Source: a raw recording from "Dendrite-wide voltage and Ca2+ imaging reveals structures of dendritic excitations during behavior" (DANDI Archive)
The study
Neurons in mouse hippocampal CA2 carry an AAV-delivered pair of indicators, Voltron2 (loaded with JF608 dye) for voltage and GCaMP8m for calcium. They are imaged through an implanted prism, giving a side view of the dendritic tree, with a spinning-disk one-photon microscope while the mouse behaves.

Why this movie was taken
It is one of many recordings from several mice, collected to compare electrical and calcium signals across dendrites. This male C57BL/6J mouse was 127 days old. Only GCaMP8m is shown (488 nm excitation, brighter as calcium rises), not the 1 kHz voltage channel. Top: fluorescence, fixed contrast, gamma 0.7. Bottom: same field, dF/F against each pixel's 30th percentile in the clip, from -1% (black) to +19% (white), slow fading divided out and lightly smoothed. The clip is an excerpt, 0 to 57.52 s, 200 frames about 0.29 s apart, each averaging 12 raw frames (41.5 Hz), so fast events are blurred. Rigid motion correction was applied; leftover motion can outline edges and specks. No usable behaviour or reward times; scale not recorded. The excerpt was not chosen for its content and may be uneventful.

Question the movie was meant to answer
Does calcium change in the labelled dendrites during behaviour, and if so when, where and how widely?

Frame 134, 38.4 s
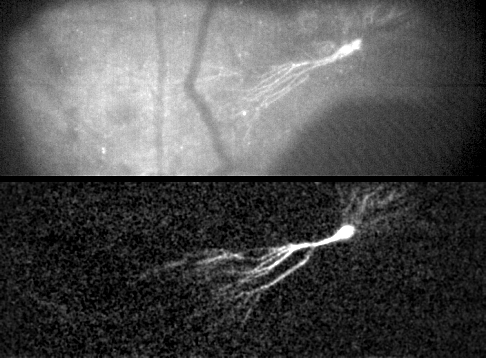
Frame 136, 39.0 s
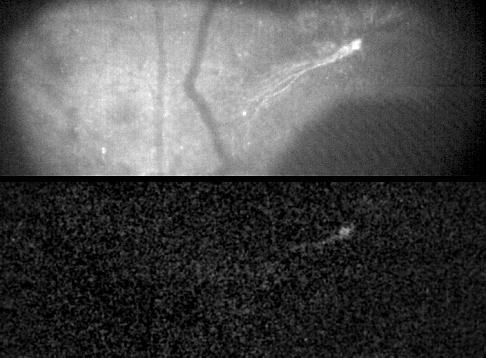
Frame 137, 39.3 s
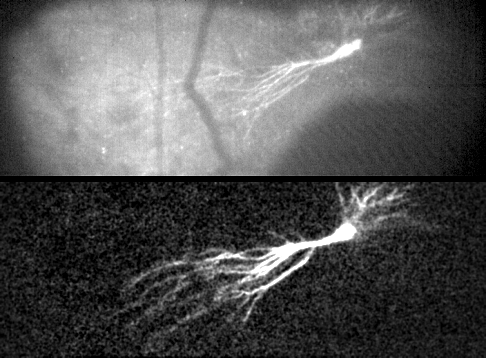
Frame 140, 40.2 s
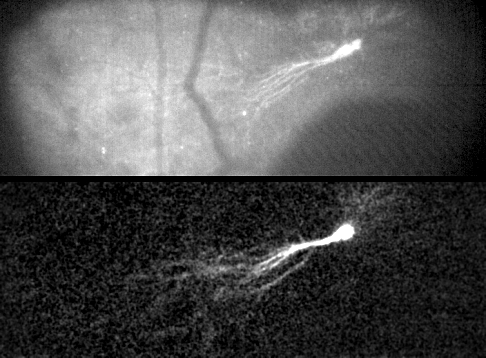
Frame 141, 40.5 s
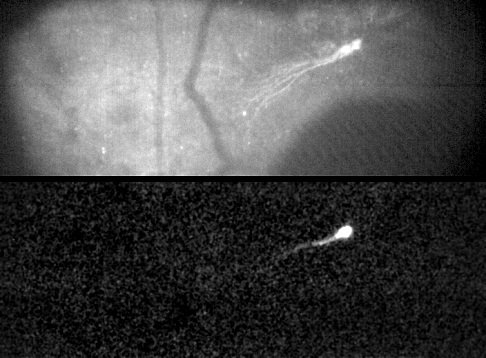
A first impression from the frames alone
Trunk calcium holds for about 0.6 s while the distal tree drops out, then trunk and branches collapse in one frame. Frames: trunk and soma stay clipped from 39.6 to 40.2 s (earlier measurement about 20 to 22% in the trunk near the soma) while distal and basal branches fade. By 40.5 s the trunk is weak and the branches are gone. After the first event the same trunk lost two thirds of its rise in one frame. Inference: calcium entry continued but its spatial reach shrank, as with a spike train whose backpropagation fails progressively, or a dendritic plateau retreating toward the trunk before ending abruptly. Indicator non-linearity could sharpen the collapse.

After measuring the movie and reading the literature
Slower calcium decay near soma, not retreat
In one hippocampal neuron calcium near the cell body outlasted calcium in the branches for under a second, but one shared stream of activity, clearing more slowly near the cell body and averaged over 0.29 s frames, is enough to explain it.

The tests that would settle this, unaveraged 41.5 Hz calcium and the simultaneous voltage, could not be run. The one test of mechanism that could be run came out against the idea that calcium entry shrank toward the trunk.

The cell is the dimmer of two labelled CA2 neurons. It lights up throughout at 39.3 s, stays active for about a second and fades by 40.5 s [1]. I measured the linearised fluorescence panel because the change panel is clipped [5].

What is seen, in one event of one neuron: the first 40 pixels or so from the soma hold at 0.59, 0.63 and 0.68 of peak in frames 138-140, while the rest of the dendrite goes 0.66, 0.59, 0.40, and then falls to 0.02 in frame 141 [35]. Beyond 40-50 pixels the trunk does not hold and the apical branches fall together, the farthest no faster than the nearest [17]. Part of the visible contrast comes from weak branches meeting the display floor beside a clipped trunk. The collapse is ordinary: all three event ends in this neuron drop to 6-19% in one frame [30].

No compartment fits a single decay from the peak [30], so entry continued after the first frame. Did its reach shrink? Frame ratios first suggested so: frames 142 and 143 match near the soma but differ in the dendrite, and frame 140 is more proximal than 144 [35]. But each frame averages 12 raw frames. If both compartments receive the same input, the soma end clears in roughly 0.2 s and the dendrite in under 0.1 s, then spikes that stop early within a frame leave the soma end bright and the branches dim. That model fits frames 137-141 within 1.2 standard errors [38]; equal clearance does not (chi2 98.5 against 23.3) [39]. So the averaging, with unequal clearance, could have produced the finding.

Among five other movies, one shows the pattern clearly, two weakly or inconsistently, two not [21, 31]. In the clear one, rec_16245446, a 'retreating' event and an even event fit one shared set of clearance times [39]. Shrinking reach was needed in none of three events tested.

Three measurements go against my reading. Frame 142 is 3.5 standard errors (2.3 in the next bin out) too bright near the soma [38]. Frame 140's pattern is not a scaled copy of the peak [20]. One bundle rises then while its neighbours fall [28]; it was found after the fact and may be an overlapping neurite or slight blur. The fitted model is also flexible, so it shows sufficiency only.

Slower soma-end calcium is already reported in CA3 during navigation (PMC13475495) [25], and weakening backpropagation is well reviewed (PMC13050696) [36]. Spikes, plateau and backpropagation remain untested here. The source preprint could not be read [4, 26].

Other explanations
1. Backpropagation weakening progressively during a spike train (25%). For: known behaviour (PMC13050696 [36]); frames 142-143 have equal proximal (0.33, 0.32) but different dendritic levels (0.07, 0.20) [35], and 140 against 144 differ in ratio (proximal +0.18 +/- 0.06, dendrite -0.05). Against: the ratio shift at 140 is reproduced without any change in reach [38, 39]; only frame 142 resists; no graded fall with distance beyond 40 px [17].

2. Dendritic plateau retreating to the trunk (5%). Against: no travelling edge; the abrupt end matches isolated events. Calcium alone cannot separate a plateau from spikes.

3. Display, motion, soma glare or the other neuron as the full cause (5%). Display clipping exaggerates the contrast [5, 20]. Shifts are 0.06 px or less [24]; bright neuron excluded [35]. Glare at 20-26 px is 0.25 units at 140, but at 12-16 px (14 pixels) 1.35, so the innermost bin is insecure [20].

4. Local input or an overlapping out-of-focus neurite in frame 140: could explain the rising bundle only.

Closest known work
PMC13475495 (opened in part [25]): nearest. CA3 pyramidal cells imaged during virtual navigation; somatic calcium transients rise and decay more slowly than dendritic ones, and dendrite-soma amplitude correlation falls with distance. Same: slower kinetics at the soma end. Differs: CA3, two-photon, GCaMP8s, soma rather than soma plus first trunk stretch.

PMC13050696 (opened in part [9, 36]): review; later spikes in a train shrink in dendrites, fail at branch points, and sister branches differ. It would cover rival 1; mostly slice.

PMC6974354 (opened in part [22]): V1 layer 5, awake; about 40% of somatic events attenuate with distance. Differs: between events, cortex.

PMC10060165 (opened in part [19]): jGCaMP8m kinetics, Hill coefficient about 2, near linear to ten spikes.

PMC4270080 (opened by keyword only [34]): CA2 dendritic sodium spikes in slices; not a test of this.

Left as new: nothing established beyond one more cell type showing slower perisomatic clearance.

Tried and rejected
My own first reading (reach shrinks during the event) was dropped after the shared-input test [38, 39].
Single exponential from the peak: rejected [30].
Equal clearance everywhere: rejected [39].
Frame-by-frame clearance plus power law: fits poorly, but it ignored sub-frame timing [35].
Gradual dropout along the apical tree: not found [17].
Scaled-137 synthetic display: reproduces much of the distal fading but understates the trunk, partly because 137 is clipped [20].
Motion: small; slight blur at 140 not excluded [24].
Bright-neuron bleed-through: rejected [35].
Repeated frames: none (smallest frame difference 5.2) [5].
Soma and trunk cores are saturated and unmeasurable [5, 17].
Missing tests that cannot be run here: 41.5 Hz calcium and 1 kHz voltage. Searches ran out [37].

